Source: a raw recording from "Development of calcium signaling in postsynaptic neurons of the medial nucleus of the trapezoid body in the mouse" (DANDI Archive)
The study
The medial nucleus of the trapezoid body (MNTB) is an auditory brainstem relay of glycinergic neurons, each driven by a giant glutamatergic synapse, the calyx of Held. The authors imaged calcium in slices from mice aged one day to three weeks, spanning hearing onset (about day 12), during receptor agonists or electrical stimulus trains.

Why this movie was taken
It is one of many recordings in the collection, not chosen for what it shows, and may be uneventful. It is a 100 Hz electrical stimulation trial in a postnatal day 14 mouse (a copy is filed as day 7), sex not recorded. Widefield GCaMP fluorescence brightens as calcium rises. Left: fluorescence, fixed contrast, uncorrected for bleaching. Right: smoothed dF/F against each pixel's running 40 s median, linear trend removed; black -2.7%, dark grey no change, white +8.0%. Slow or sustained changes are therefore reduced on the right; paired light and dark edges suggest movement, and horizontal bands or uniform shifts may be optical. 80 frames over 0-158.1 s, about 2 s apart; every second raw frame kept, pixels binned 4x4, no motion correction. Stimulation times and scale are not recorded; orientation may be rotated or mirrored.

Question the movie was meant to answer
Does fluorescence in MNTB cells change during the recording with 100 Hz stimulation and, if so, when, where and for how long?

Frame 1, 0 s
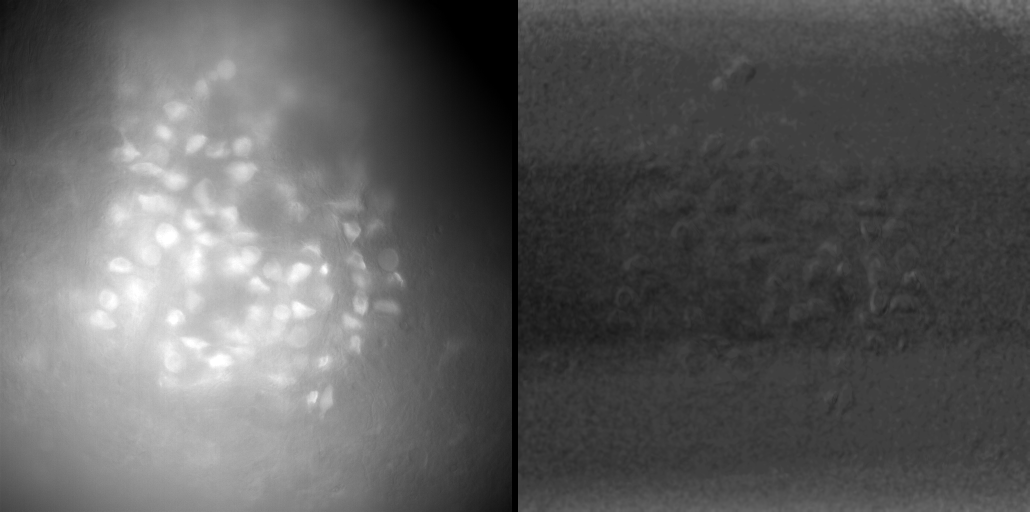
The MNTB principal neurons sit here as a cluster of several dozen compact, rounded or angular GCaMP-filled somata, with blurred cells below the focal plane adding haze. Each is normally driven by one calyx of Held, whose many release sites dump glutamate onto the soma. AMPA receptors, with an NMDA contribution that shrinks during development, depolarise the cell, so calcium can enter through NMDA receptors and voltage-gated channels, perhaps with store release. Pumps, exchangers, stores and mitochondria then clear it. At day 14, just past hearing onset, the synapse should follow 100 Hz, but in other work AMPA currents have sped up and action potentials shortened by this age, so calcium entry per spike may be small. If this is really a day 7 slice, larger and slower responses would be plausible. The train asks whether input outpaces clearance, and in which cells.

The neurons appear to be at rest: no soma stands out as a filled bright spot in dF/F. Faint rims and paired edges around cells suggest slight tissue shift, and the broad horizontal bands ignore the nucleus's borders, so are probably optical. Brightness differences between somata mix expression, depth and resting calcium, so they do not show which cells are active.

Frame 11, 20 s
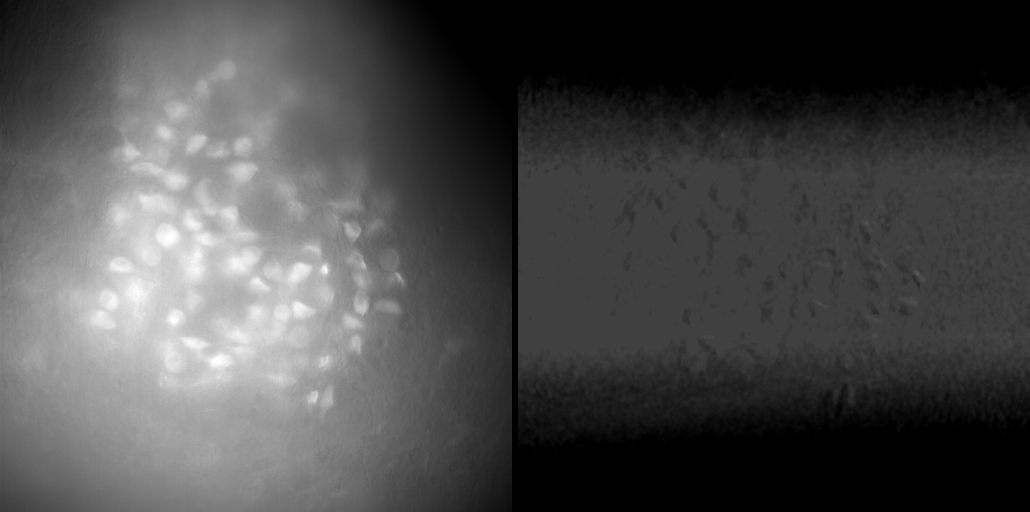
The MNTB neurons still appear to be at rest: no soma brightens as a filled body in dF/F, and the raw fluorescence keeps the same pattern of bright and dim cells. Around 10-14 s many cells, especially the sharply focused column along one edge of the nucleus, gain a light rim on one side and a dark rim on the other. A real calcium rise should fill a soma, so the tissue probably shifted slightly; most of this has faded by 16 s. The faint dark patches left on some somata are too weak and patchy to call a calcium fall.

Deep dimming above and below the nucleus at 14 s and again at 20 s crosses cell-free tissue in straight bands and is absent at 16 s, so it is probably optical.

Either the train has not begun, or calcium entry is too small or brief to register at this sampling. Efficient clearance or weak entry per spike could hide a response, but silence alone cannot separate these.

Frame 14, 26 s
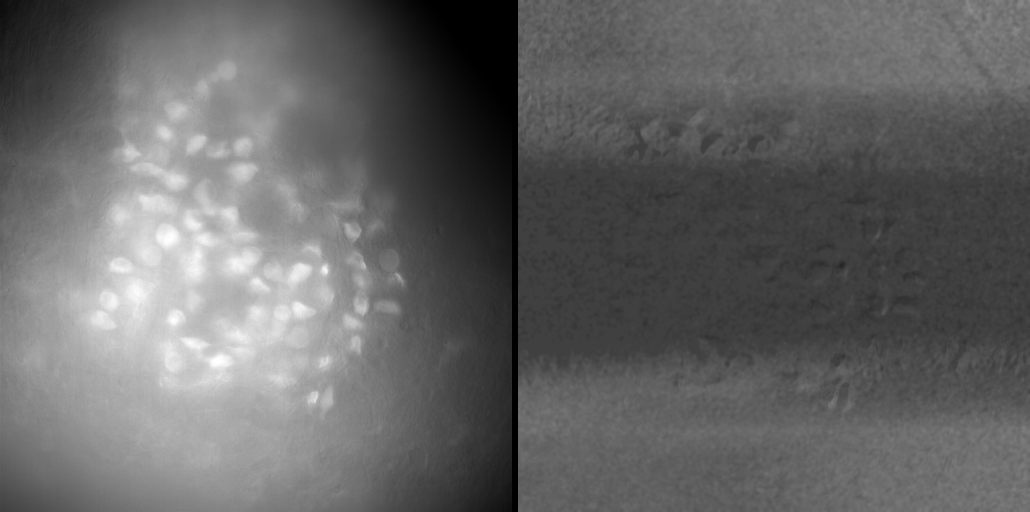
The MNTB neurons still show no convincing calcium response: the raw pattern of bright and dim somata holds, and no cell fills with a dF/F rise that outlasts the flicker. By 26 s the tissue above and below the nucleus has swung from deep dimming to brightening, including areas without visible somata. A calyx-driven response should follow individual principal neurons, not straight bands, so this reversal supports an optical cause, such as unstable illumination or readout.

Several somata near the upper margin look dark beside light edges, and two cells at the lower margin keep thin light outlines from 22 to 26 s. These are rims rather than filled bodies, and many now lie along the cells' upper and lower edges instead of their sides, so the slice has probably shifted in a different direction. Unevenly added light could also make bright cells look relatively dark, so I would not read them as losing calcium. Whether the calyces have been driven yet remains unknown.

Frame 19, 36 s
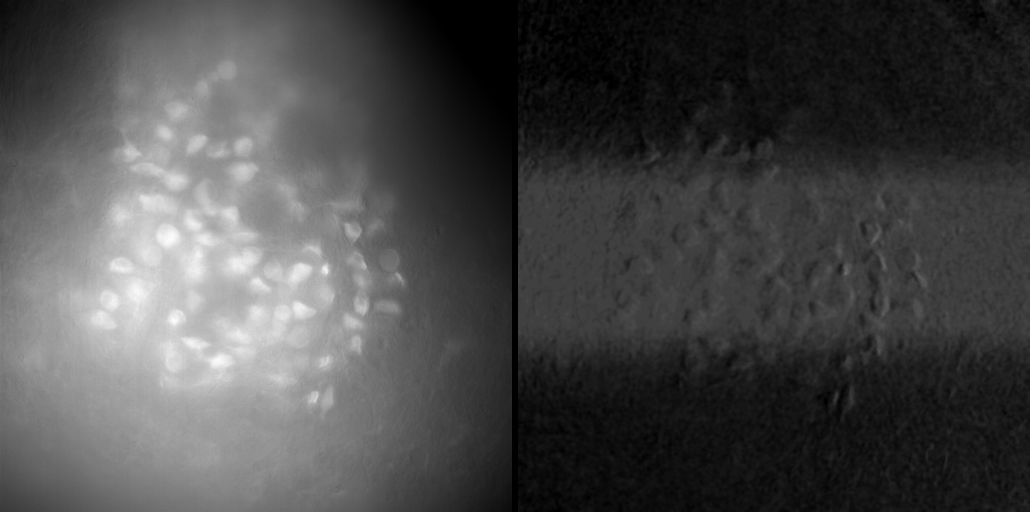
The MNTB neurons still show no calcium response that I can separate from motion. Their somata are nearly featureless in dF/F at 30 s, then reappear together from 32 to 36 s as thin rims and paired light and dark edges, strongest in the sharply focused column at the nucleus's edge. Principal neurons driven by their calyces should fill across the cell body, and GCaMP's slow decay should help a sizeable response last into the next frame. Here the interiors stay near baseline or slightly dark, so renewed sideways slip of the slice, perhaps with a small focus change, explains the pattern better than calcium entry.

The tissue above and below the nucleus brightens until 30-32 s, returns near baseline at 34 s and is deeply dimmed at 36 s. Cells and cell-free tissue change together across straight borders, which argues against neuropil activity or synchronous calcium clearance and again favours optics. Small responses within these bands could be masked, so silence is better supported in the nucleus's centre.

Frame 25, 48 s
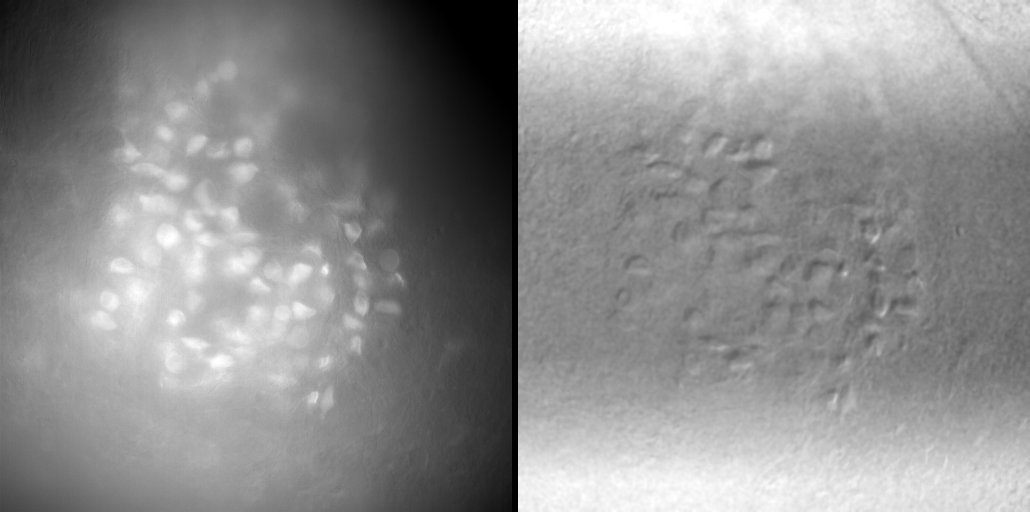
The MNTB neurons still give no convincing calcium response, even though the whole field jumps in dF/F at 48 s. Calyx-driven entry should lift principal somata above the tissue around them. Instead the rise is strongest in the bands beyond the nucleus, including dim corner tissue with no visible cells, while many soma interiors stay level with or darker than their surroundings. Synchronous axon and neuropil activity could brighten tissue between cells, but would not favour those bands over the nucleus, so a change in illumination or readout is more likely.

The sideways rims fade by 40 s; from 42 to 48 s light and dark borders build gradually along the upper and lower edges of many somata, as expected of slow slice drift rather than a train-locked rise. Two or three scattered somata, including one beside the dark gap, gain about 0.5% over their surroundings between 38 and 44 s and hold it to 48 s. The gain fills the cell and exceeds the scatter of the other somata, so weak calcium entry is possible, but the drift develops over the same seconds and could cause it. None of them steps up with the field at 48 s. Whether any soma stays brighter than its surroundings after the background settles is the useful test.

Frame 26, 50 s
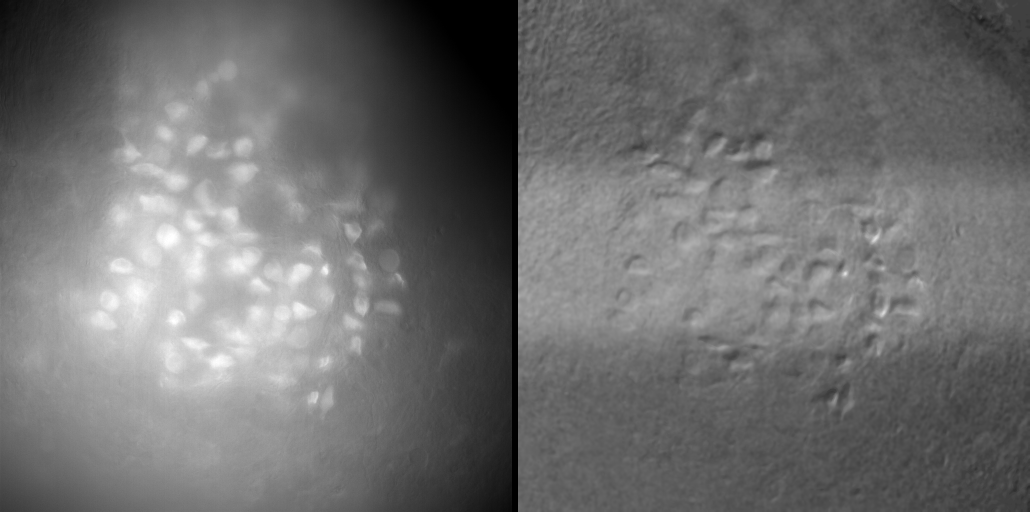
The MNTB neurons fail the test set by the 48 s jump: as the tissue above and below falls back to near or slightly below baseline at 50 s, no principal soma is left holding a filled dF/F rise. GCaMP's slow decay should have left driven cells brighter than their surroundings for at least part of this interval. Instead, the same dark upper and light lower edges persist almost unchanged on the same somata, including the sharply focused column and the pair at the lower margin, as expected if the slice stays displaced.

The brightening now sits in a band across the middle of the nucleus. It reaches cell-free tissue on both sides and excludes neurons just beyond its straight borders, so synaptic or neuropil calcium is an unlikely source and unstable light or readout remains the better explanation. The centre is therefore no longer the cleanest place to judge silence, and a weak response shared by its cells could be masked.

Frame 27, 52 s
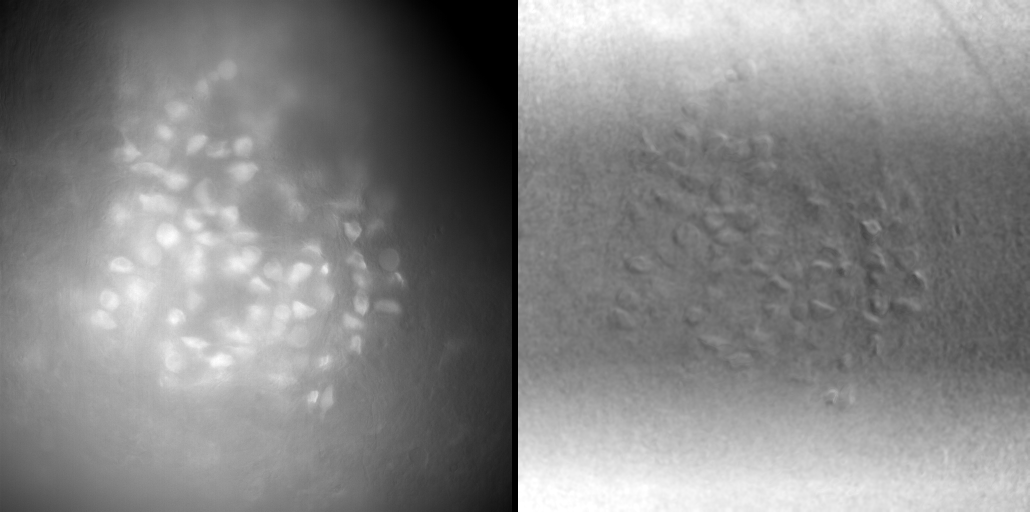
The MNTB neurons again show no clear calcium rise, and this is a better moment to judge: the raw fluorescence in the middle of the nucleus is back to what it was at 46 s, before the jump, so a response sustained in its cells should no longer be hidden by the added light. The middle still looks somewhat light in dF/F, but evenly, cells and surroundings alike. Most soma interiors match the tissue around them. The dark upper and light lower edges have faded, and several cells now carry a thin light upper edge instead, so the slice has probably slipped back within about 2 s, by roughly a twentieth of a soma diameter, perhaps with a small focus change.

One neuron at the top of the sharply focused column is lighter around its whole outline and slightly inside. That could be weak calcium entry, but refocusing would do the same, and only persistence would favour calcium.

The strong brightening has moved to the tissue above and below the nucleus, including cell-free areas. Swapping places with the centre this quickly fits unstable light or readout, not synaptic activity spreading between cells.

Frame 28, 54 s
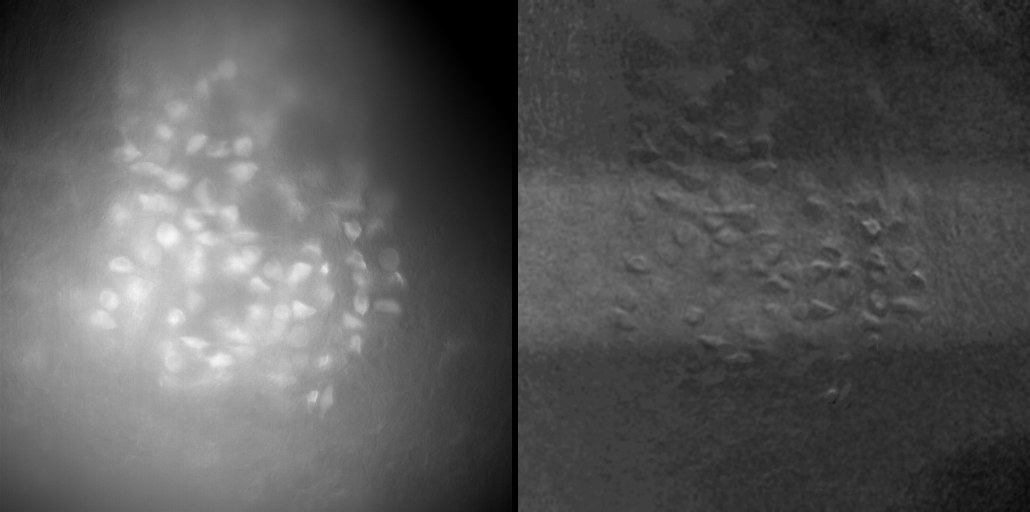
The MNTB neurons still show no calcium rise that stands apart from tissue movement. Light upper and dark lower edges have sharpened together on many somata, from the centre of the nucleus to the focused column. This reverses the polarity seen at 48-50 s, so the slice has probably slipped further past its earlier position rather than simply returned. Calyx-driven entry should instead fill each soma without a matching dark edge.

The neuron at the top of the column keeps its light outline, and a few central somata look faintly paler inside. My earlier test was too generous, because a lasting displacement or focus change would persist just as GCaMP decay would. A filled rise that outlasts the rims is needed.

The tissue above and below has dropped from strong brightening to slightly below baseline within 2 s, and the middle loses about 1% of its raw brightness with it, cell-free areas included. A loss shared by cells and empty tissue again points to light or readout, not calcium clearance, and a weak response common to all central cells could still be masked.

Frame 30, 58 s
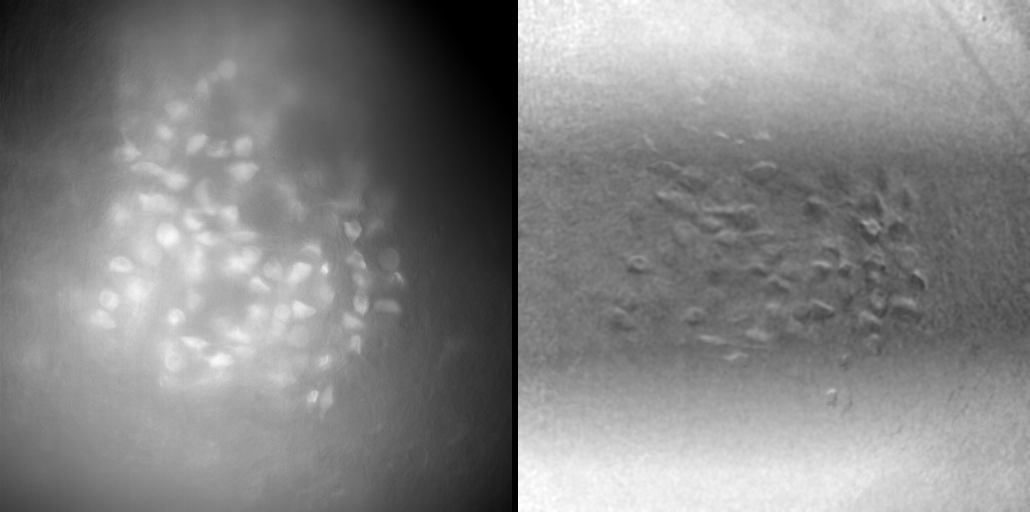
The MNTB neurons still show no calcium rise that can be separated from displacement. The clearest view comes at 56 s, when the tissue above and below the nucleus has returned near baseline and the background is fairly even, yet the somata carry much the same light upper and dark lower edges as at 54 s. These persist at 58 s, so the slice probably settled in its new position. The neuron at the top of the focused column holds its light outline without filling further. A few cells near the nucleus's lower margin look pale across more of the body, but they too are mostly edge-like, and slight refocusing could explain them.

At 58 s the tissue above and below brightens strongly within 2 s, while the central neurons stay close to their surroundings. Even the dim, cell-free corner rises, so a row-wise change in light or readout is more likely than calyx-driven or neuropil calcium. Responses of cells near those bands could be masked.

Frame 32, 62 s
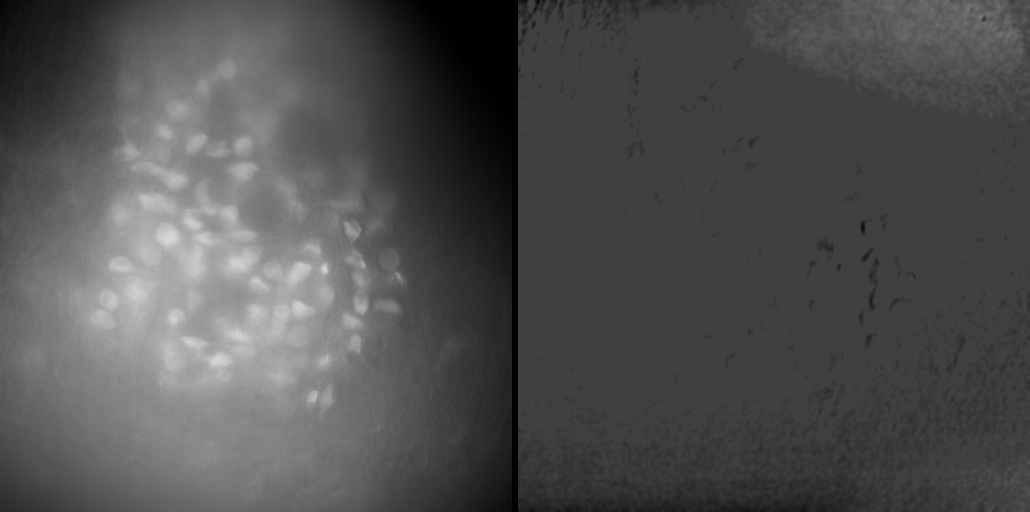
The MNTB neurons show no recognisable calcium response from 58 to 60 s: the same light upper and dark lower edges persist, no soma fills, and the neuron at the top of the focused column does not brighten further. At 62 s the raw fluorescence of somata and surrounding haze drops together within 2 s, while the cells keep their shapes and relative brightness. Calcium clearance should dim active neurons more than the tissue around them, so a loss of excitation light or a change in readout is more likely than the end of a synaptic response.

The almost perfectly flat dF/F at 62 s should not be read as neurons at rest. When brightness steps down across the field, a frame at the step can equal its own running median, which erases real differences between cells. The few dark specks, mostly along the focused column, are probably motion edges escaping that cancellation. Calcium activity at this moment cannot be judged, and raw soma brightness relative to surrounding tissue is now the safer guide.

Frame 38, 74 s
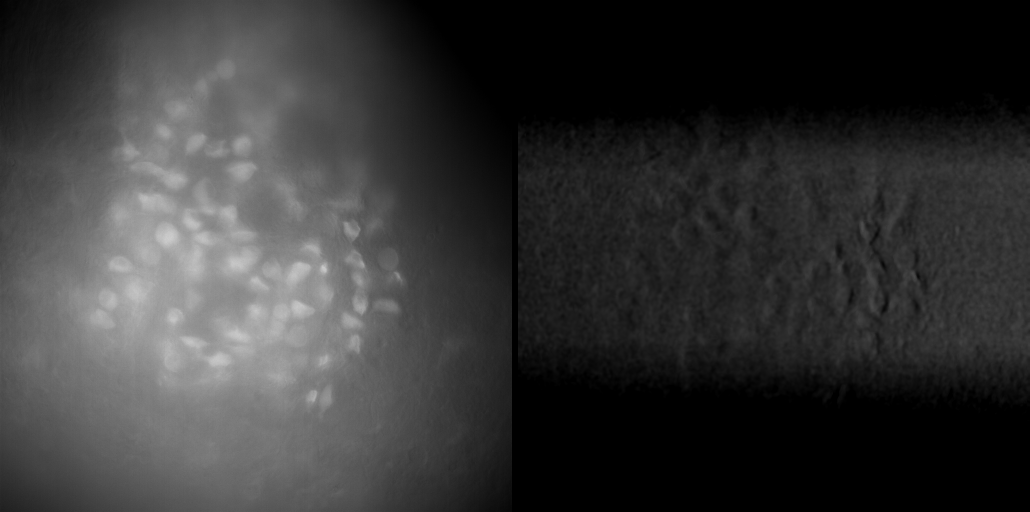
One small patch at the upper end of the nucleus gives the best candidate so far for a real calcium rise, but the MNTB neurons as a population do not respond. By 64 s a diffuse area about one and a half somata wide, beside a dim cell, brightens above its surroundings. Its raw excess is greatest at 68-70 s and is still partly present at 74 s, although dF/F loses it sooner among motion edges. Its filled shape, gradual fade and lack of a matching dark edge fit a GCaMP transient, perhaps in neuropil, an astrocyte or an out-of-focus principal neuron. Local refocusing remains possible, and because it begins within the same few seconds as the loss of light, uneven dimming could contribute to its start, though not to its growth once the light has settled. Electrical stimulation can recruit only some calyces in a slice, so one responder would not be surprising, but nothing links this patch to the train.

Elsewhere dF/F falls at 64 s and recovers slowly, partly because the running median adapts to the lower light level. The focused column again develops sideways rims from 70 s, suggesting slippage, while straight-edged dimming beyond the nucleus at 74 s looks optical.

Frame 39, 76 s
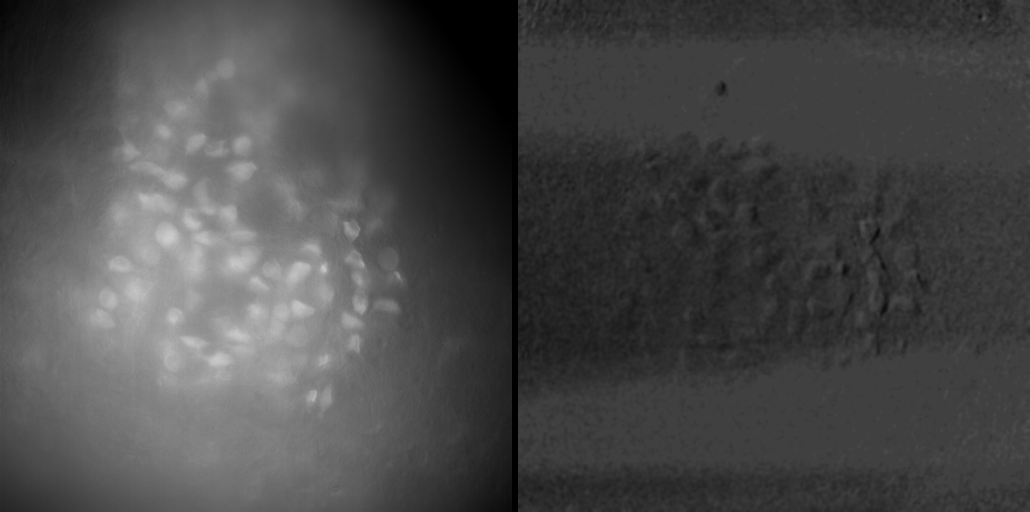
The MNTB neurons show no new filled calcium rise at 76 s. The focused column keeps the sideways rims seen at 74 s, with dark edges on the same flank, so the slice probably remains displaced. More central somata look faintly paler than the slightly dimmed tissue around them, but raw fluorescence shows no matching brightening. The diffuse patch at the upper end is fading in raw fluorescence but has not quite gone.

One small dark spot stands out at the upper end of the nucleus, on a dim soma just over one cell diameter from the centre of that patch. It lies in a band that is almost perfectly flat, probably because this frame equals its own running median there. The soma's raw brightness relative to its neighbours has changed by only about 0.2%, so I would not read the spot as a calcium drop; its baseline in dF/F probably differs from that of its neighbours. Being a separate cell, it says nothing about whether the patch was calcium or refocusing. The flat bands cross cell-free tissue and say nothing about whether neurons there are quiet.

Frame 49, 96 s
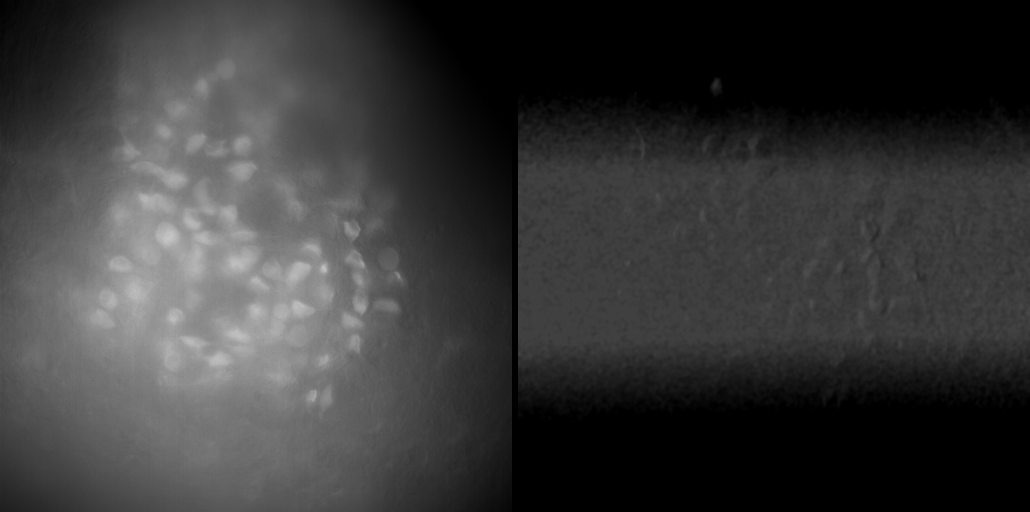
One dim soma at the upper end of the nucleus undergoes a real calcium rise, while the other visible MNTB neurons show no comparable response. Measured against the tissue beside it, the cell starts to brighten at 82-84 s, climbs fastest at 86-90 s and peaks at 92 s, about 4% up. In dF/F its centre stays dark through 84 s, a light ring forms at 86 s and the body is filled by 88 s. At 96 s it looks smaller there, but the raw soma still holds about 95% of its rise; the dark band over it makes it look weaker. It keeps its contrast while the bands reverse around it, has the size of one soma and has no paired dark edge, so shared light changes, slippage or refocusing explain it poorly.

A build-up over about 8-10 s in one cell suggests store release, sustained firing or glial activity rather than abrupt recruitment of many calyces, but no stimulus time is recorded. This cell lies just over one diameter from the diffuse patch of 66-70 s and did not brighten then, so the two are neighbouring events rather than one cell recurring. Its dark spot at 76 s is probably a running-median effect, since the median there already includes frames from the coming rise.

